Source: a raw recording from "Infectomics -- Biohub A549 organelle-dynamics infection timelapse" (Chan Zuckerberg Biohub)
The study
Live A549 human lung adenocarcinoma cells carrying fluorescent reporters are filmed in 3D on Mantis, a combined label-free and light-sheet microscope, either uninfected or infected with dengue or Zika virus (MOI 5). With this marker, 81 fields were filmed per condition, one well each.

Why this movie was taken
It is one field of the uninfected control (no virus or vehicle added), for comparison with the infected wells; it was not chosen for what it shows. Left: fluorescence, green = CAAX-mScarlet (plasma membrane), magenta = H2B-IFP (nucleus). Right: label-free phase of the same field, one plane. No channel reports infection. 11 frames, 120 min apart, from 5 h to 25 h after the other wells were infected (taking the archive's 'hours post perturbation' as the first frame); no clock is printed. 0.260 µm per pixel. Fluorescence is a projection that may not span the cells' whole depth, shown with gamma 0.7 and fixed contrast; the brightest parts can saturate. Bleaching, drift and focus are not corrected. Fields of one well can overlap, so they are not independent replicates.

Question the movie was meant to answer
Without virus, what do the cells' outlines, nuclei, number and arrangement do over these 20 h, as a baseline for the infected wells?

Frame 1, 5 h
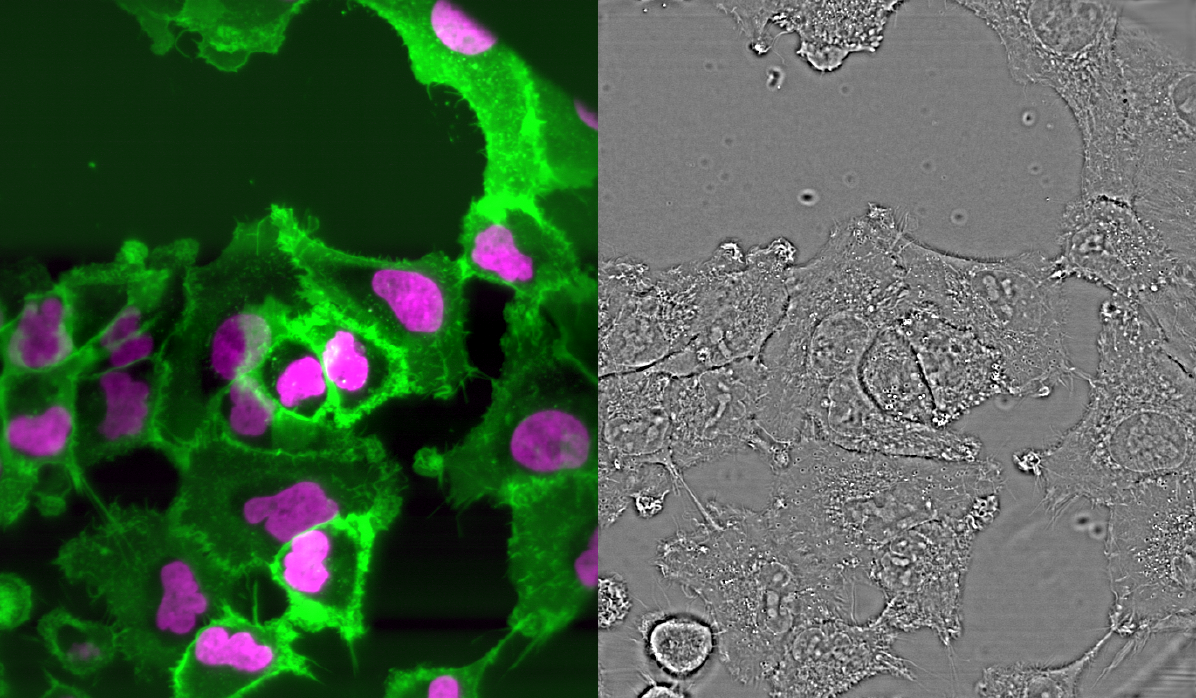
These are A549 cells, an epithelial line from a human lung adenocarcinoma, growing as a loose sheet that crawls, ruffles and divides. CAAX-mScarlet is held in the plasma membrane by its lipid-modified tail, so it marks cell edges, protrusions and folds; H2B-IFP is built into chromatin and shows nuclear shape, condensation and division. Dengue and Zika viruses replicate on ER membranes in the cytoplasm and can eventually damage or kill cells, so these uninfected cells show how much movement, division and death occur without virus.

At 5 h the culture is subconfluent: islands of flattened, well-spread cells border large cell-free areas, leaving them room to migrate and proliferate. Fine membrane spikes and ruffles fringe many free edges, consistent with active protrusion, though some thin strands may be retraction fibres. Nearly all nuclei are in interphase, with smooth to deeply lobed outlines and no clear mitotic plate. Two compact cells in the central island share a straight border and have similar, bright nuclei; they are probably recent daughters that have not fully respread, though their division was not seen. At the lower left, one cell is rounded in phase with only faint H2B signal; it could be mitotic, loosely attached or dying, and its chromatin may lie outside the projected depth.

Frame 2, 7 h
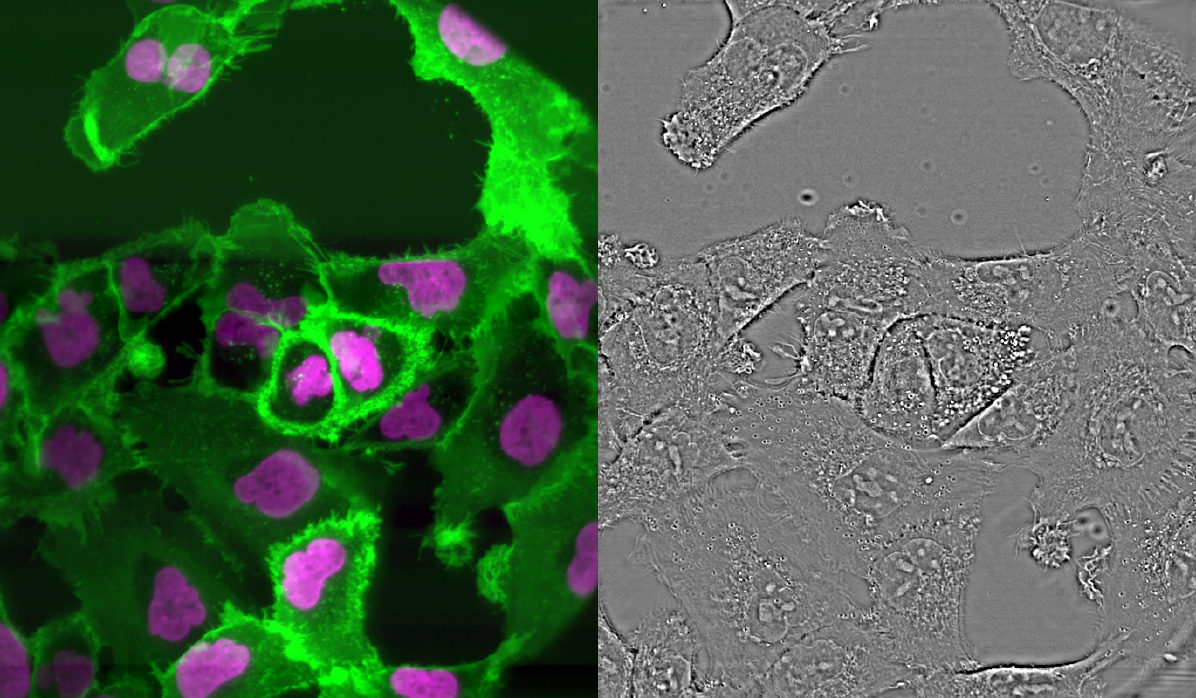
The cells are migrating and closing gaps: over two hours the central island and the cells to its right have met, and spread cells now occupy much of the space that separated them. From the top edge a polarised cell has crawled into the large open area, led by a ruffled, CAAX-mScarlet-rich front, where membrane probably folds over actin-driven protrusions. It carries two round nuclei side by side, so it may be binucleate, though a deeply lobed nucleus or an overlapping neighbour remains possible.

Nuclei deform as the cells move. One near the island's upper margin has gone from oval to deeply notched, while another below the compact pair has become rounder, probably under shifting cytoskeletal forces. A dimmer nucleus has also moved into the space just below the right compact cell.

The compact pair still has not spread, so incomplete post-mitotic respreading now looks less likely as the whole explanation; crowding or weak adhesion could contribute. A small, faint H2B body sits beside the right nucleus, possibly a micronucleus. The rounded cell at lower left is gone; a small cell with a dim nucleus and a smaller H2B body beside it now lies at about the same place, so it may have flattened there, though it was not followed. No mitotic figure is visible.

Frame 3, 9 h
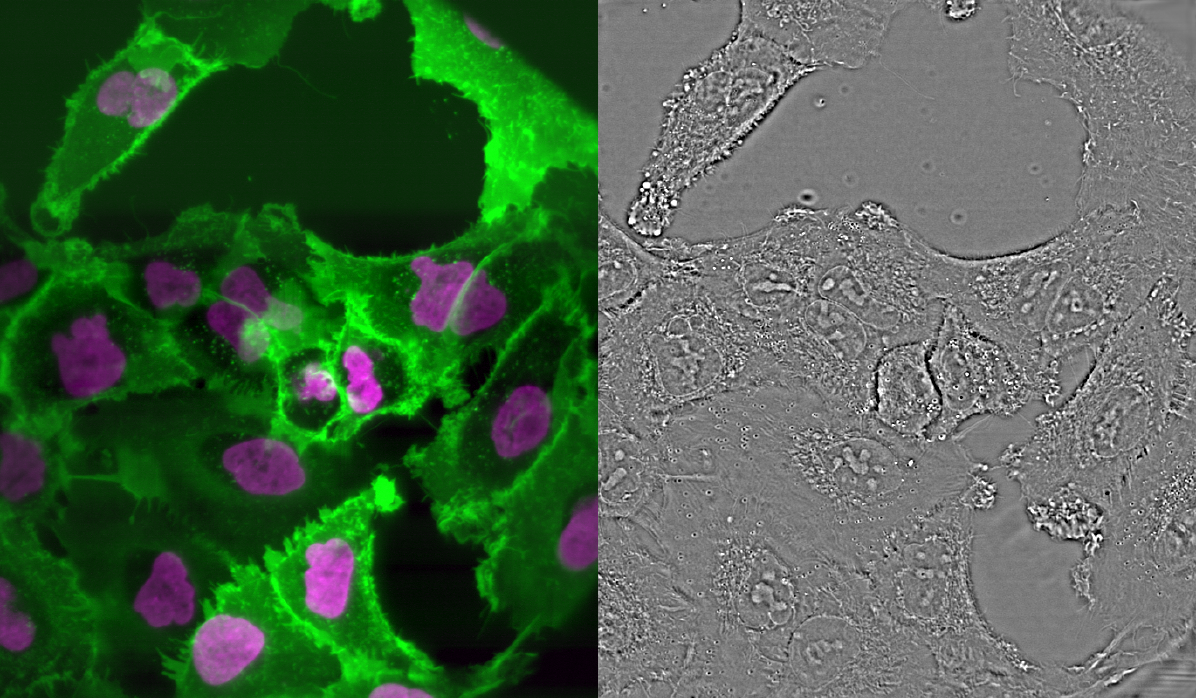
The sheet is remodelling rather than steadily closing. The small gap in the left half of the central island has filled as neighbours spread into it, but a space has opened to the right of the compact pair. The contacts reported there at 7 h were therefore partly transient, as expected where protrusion and adhesion compete with contraction.

The polarised cell has crawled across the open area until its front, now drawn into a narrow tip, reaches the sheet. Its two nuclei travelled with it and now overlap, which favours a binucleate cell.

Within the compact pair, the left nucleus looks smaller and ragged, with bright CAAX-mScarlet overlapping it, and the right has narrowed at its waist. Neither forms a mitotic plate. The left nucleus has lost about 40% of its total H2B signal without brightening, so its chromatin is not visibly condensing; part of it may lie outside the projected depth. Stress is possible, but its border is intact. Above them, a second nucleus now abuts its neighbour across a membrane boundary; it is probably the dimmer one that lay below the right compact cell at 7 h, moved up by migration. In the lower part of the sheet, a bright, lobed nucleus has become a smooth oval.

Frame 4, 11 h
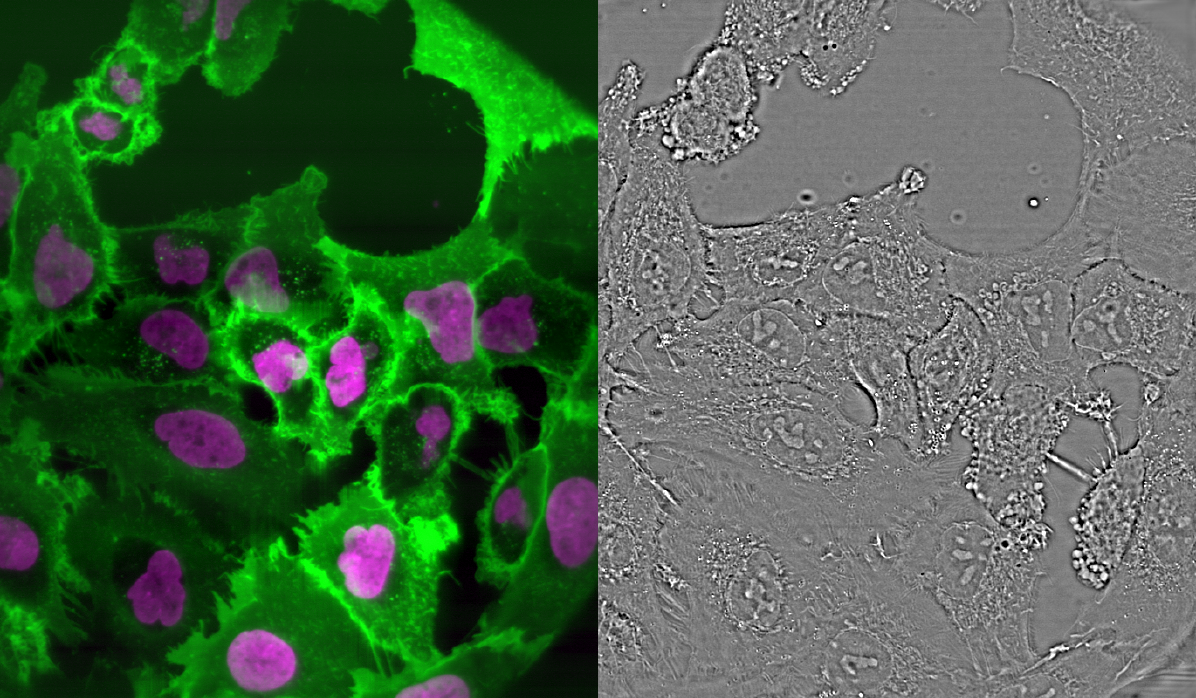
Two cells have probably divided since 9 h. The spread cell to the right of the compact pair, with its single oval nucleus, has been replaced by two smaller cells, each with a nucleus a third to two fifths the mother's area and its own CAAX-mScarlet border. The left daughter's nucleus trails a thin tail of chromatin, perhaps from chromosomes that lagged as the nucleus reformed. A thin, straight strand spans the gap between them, perhaps an intercellular bridge or a retraction fibre, and phase shows both with blebbed edges, as respreading daughters often have. The polarised cell at the open area's edge has likewise given way to two compact, adjoining cells. If it was binucleate, its chromosomes could have shared one mitosis, but a lobed single nucleus now looks at least as likely. Mitosis usually takes about an hour in such lines, so it can fall between frames; no chromosome separation was seen.

The left cell of the compact pair has spread, and its nucleus looks larger and smoother. Its total H2B signal has about doubled since 9 h, too fast for chromatin to be made, so much of it probably lay outside the projected depth then; early death looks less likely. The right nucleus still has a faint round H2B body beside it, possibly a micronucleus.

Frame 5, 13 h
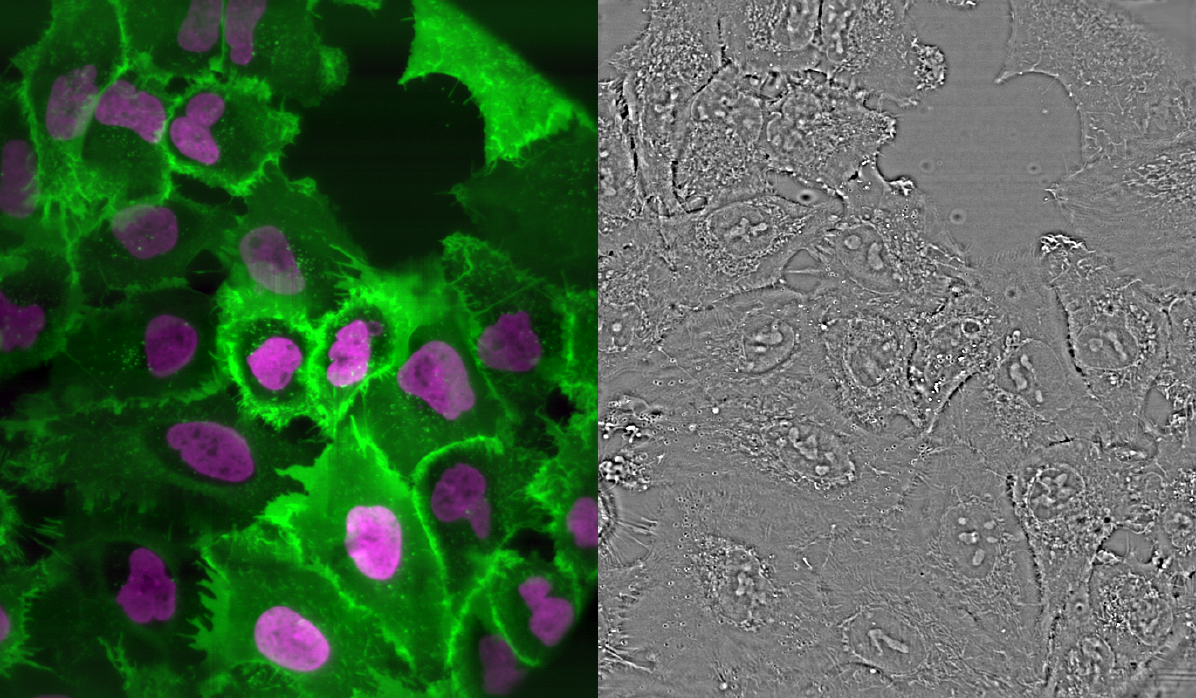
The cells born from the two probable divisions are respreading, which strengthens the case that they divided. Both pairs have lost their blebbed margins and flattened, and their nuclei have enlarged, with nucleoli now visible in phase, as expected when chromatin decondenses and nuclei re-expand in early G1. Several of these nuclei are notched or bilobed, so in this uninfected field lobing can appear within hours of division. The strand between the right-hand pair is gone, and their spreading has narrowed the gap there.

Elsewhere the cells are redistributing. The cell to the right of the compact pair has moved away from the open area and filled the space beside them, while the lower central cell extends a pointed lamella toward the pair. At the open area's right margin, the bridge to the sheet has broken and the upper cell has retracted, probably because contraction overcame adhesion.

In the compact pair, the left nucleus is now smooth, further weakening the suggestion of death. The small H2B body persists beside the right nucleus, favouring a micronucleus or a nuclear bleb.

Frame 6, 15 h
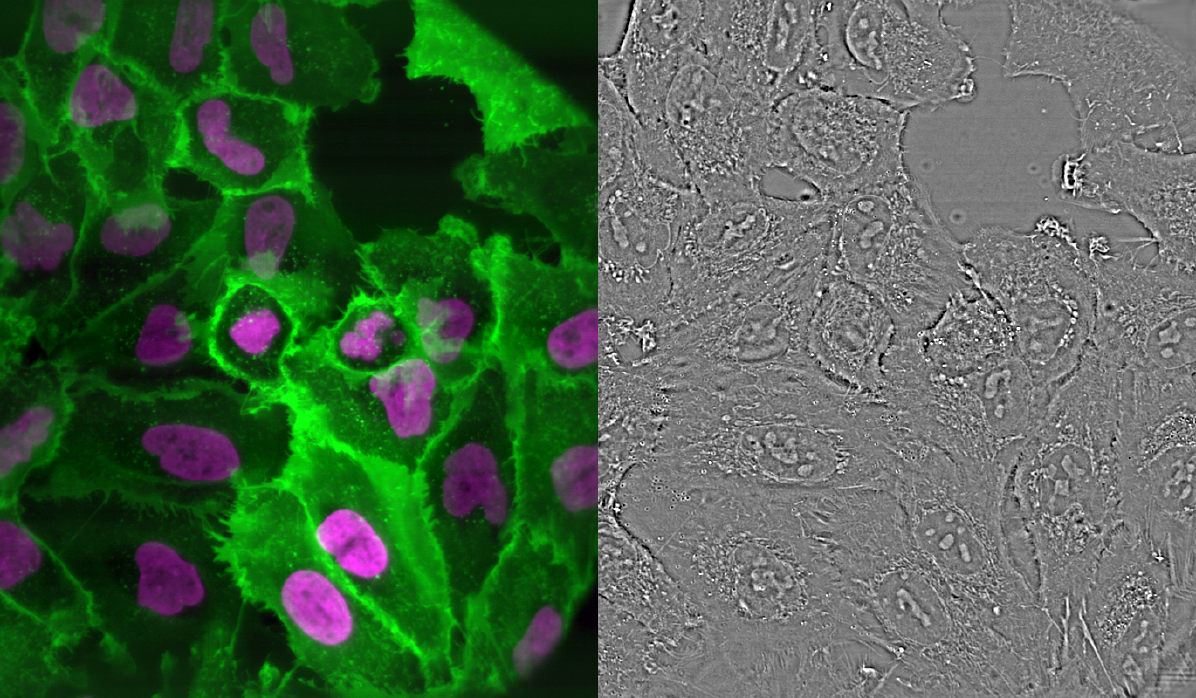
The compact pair has come apart, and their neighbours have taken up the space. The two cells shared a border at 13 h; now each has its own closed CAAX-mScarlet outline, with membrane of surrounding cells between them. Their contact was probably lost as contraction and neighbour movement outcompeted adhesion. The right nucleus has become more deeply lobed, and the small H2B body sits clear of it, favouring a micronucleus over a bleb. About half this nucleus's total H2B signal has gone in two hours, so part of it may now lie outside the projected depth, exaggerating the shrinkage. Fragmentation in early death is possible, but the chromatin has not grown denser and the cell's border is intact. A spread neighbour above the left cell also carries a small H2B body beside its nucleus, so such bodies are not confined to the compact cells. The left cell has drawn in its fringe of spikes and remains unspread.

Around them, the cell with the large notched nucleus has spread leftward, and the lower central cell has replaced its pointed lamella with a blunt front. Cells on the right have closed most gaps there, while ruffling edges narrow the open area. Membrane crosses several nuclei, suggesting that cells overlap. No mitotic figure is visible, so movement and spreading explain most of the change.

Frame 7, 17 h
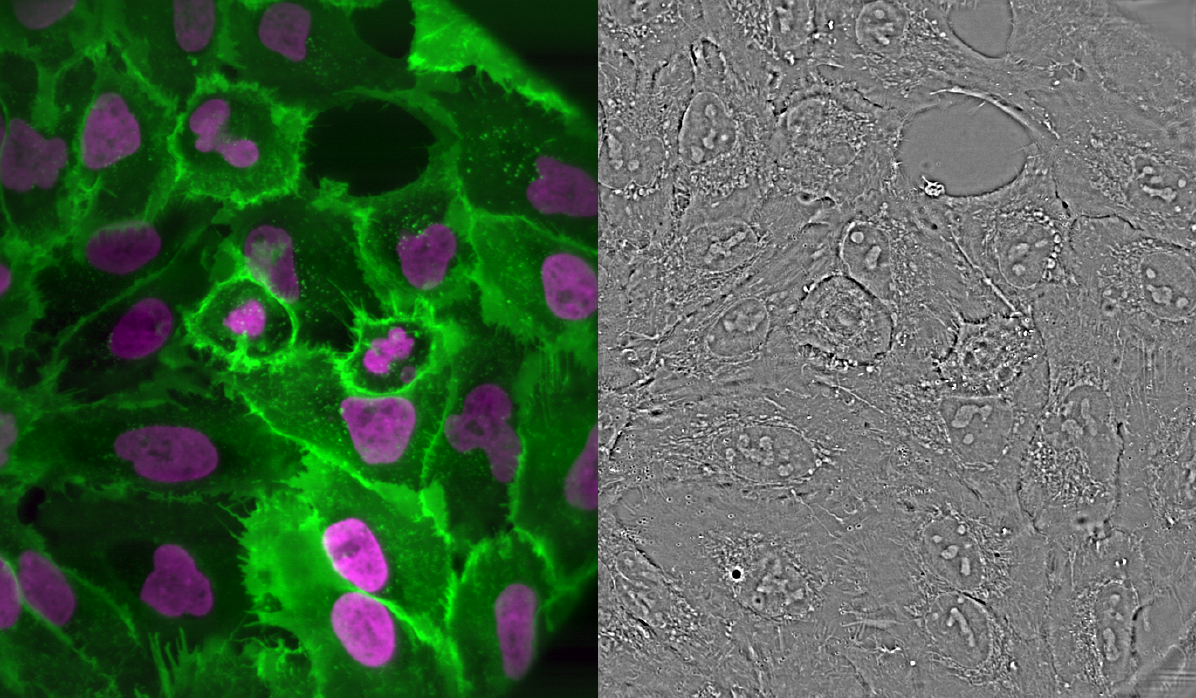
The sheet is nearing confluence as cells spread and crawl into the remaining space. The open area has shrunk to a smooth oval gap of about 600 µm² and a smaller one above it, separated by a thin strip of cell. On its right, a cell with a notched nucleus now occupies former open space, while the cell beside the right compact cell has carried its nucleus up toward the gap. The gap's smooth, concave rim suggests edges under tension, perhaps from actomyosin arcs, but actin is not labelled.

Nuclei keep deforming. The curved nucleus left of the gap is now pinched into lobes within one cell outline, so this is not division; the wedge-shaped one below the right compact cell has become broader and smoother.

The left compact cell's nucleus again looks smaller and irregular, but its total H2B signal has fallen by a third and its chromatin has not brightened. Condensation is therefore not shown; part of the nucleus probably lies outside the projected depth, as at 9 h. The right cell keeps its lobed nucleus and probable micronucleus. Both retain closed borders, so neither shows clear death. No mitotic figure is visible.

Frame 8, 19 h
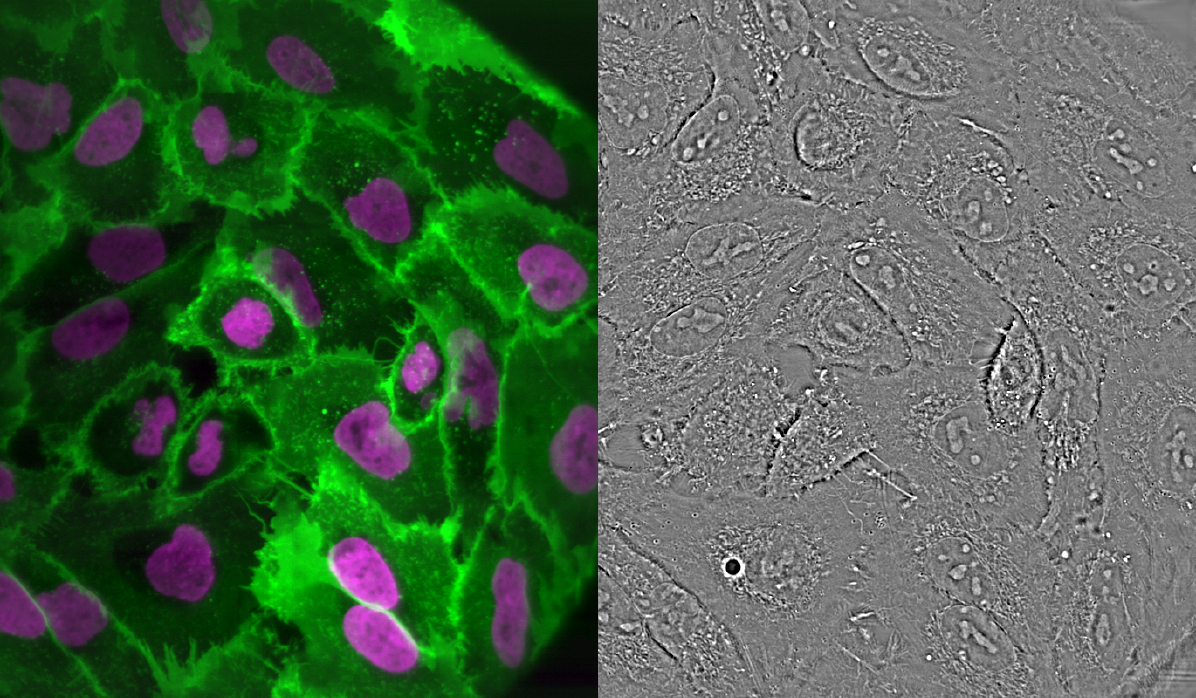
A spread cell below and left of the compact pair has probably divided. Its single large oval nucleus at 17 h has been replaced by two small, elongated, roughly parallel nuclei, each inside its own CAAX-mScarlet border, with a sharp cleft between the cells in phase. The two together carry about as much H2B signal as the single nucleus did. Small new gaps and thin strands, probably retraction fibres, surround them, as expected if the mother rounded up and pulled away from its neighbours. No mitotic plate was caught.

The oval gap has closed completely: the cell that had carried its nucleus up toward it from below has spread across much of it, bringing the nucleus to the former rim, and the cell on its right covers the rest. With the culture nearly confluent, division has continued alongside gap closure.

The left compact cell's nucleus is larger and rounder again, with nearly twice the H2B signal of 17 h, so the earlier shrinkage was probably mostly chromatin outside the projected depth, not dying. The right cell has narrowed between its neighbours, its nucleus now more compact; the probable micronucleus persists. The adjacent lobed nucleus, in one of the probable daughters from 11 h, has been lobed since 13 h and has deep clefts, so its shape may date from nuclear reassembly as well as from crowding.

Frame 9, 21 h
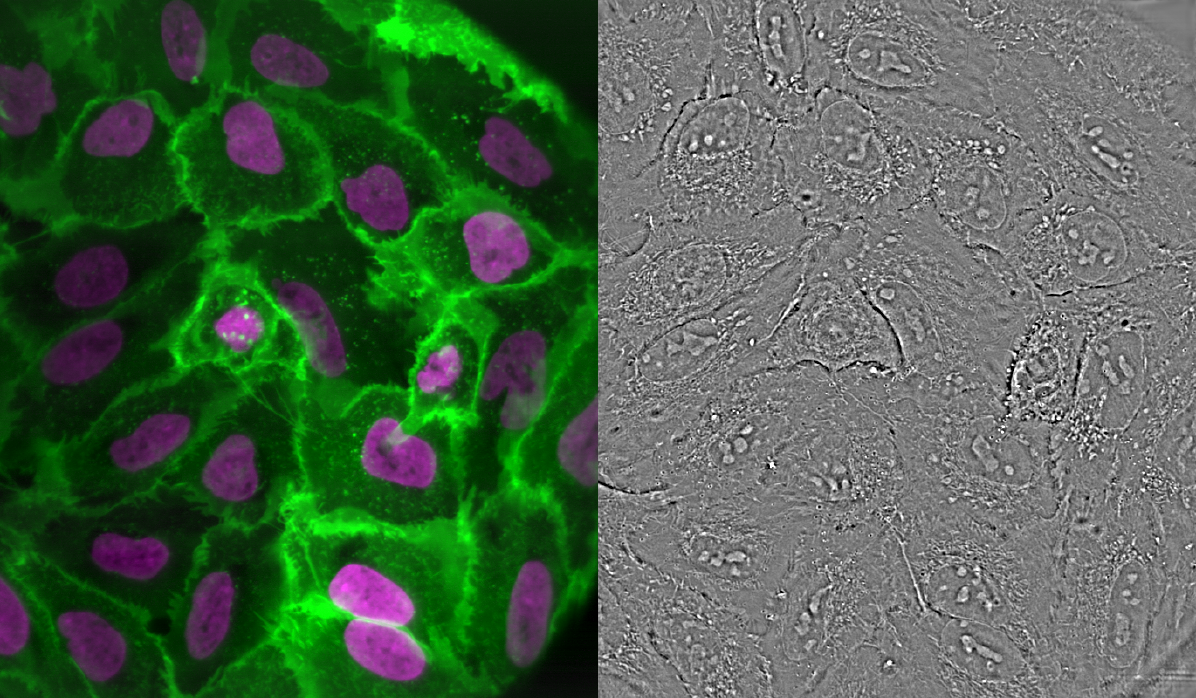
The pair from the probable division at 19 h is respreading, strengthening that reading: their nuclei have enlarged and separated, nucleoli show in phase, and the cleft and most surrounding gaps have closed. Below them, two smaller nuclei replace one large, notched nucleus. That cell may have divided too, but a nucleus at the left margin is no longer there, so a cell crawling in could explain the extra nucleus. Left of the compact pair, the upper of two dim nuclei has lost the large nucleoli it showed in phase at 19 h and its H2B looks speckled, so this cell may be entering mitosis.

Nuclear lobing is only partly reversible. Near the top, a nucleus that was pinched into unequal lobes is now one broad oval, but its H2B signal has almost doubled, so one lobe probably lay outside the projected depth before. The lobed nucleus beside the right compact cell has lost one cleft but keeps another. The notched nucleus below that cell is indented where CAAX-mScarlet-labelled membrane crosses it, perhaps from a pressing neighbour.

The left compact cell's nucleus is smaller again without brightening, overlain by bright membrane puncta, possibly endocytic vesicles. The right cell's nucleus is more irregular, and its probable micronucleus is now tucked against it. Both persist without clear death.

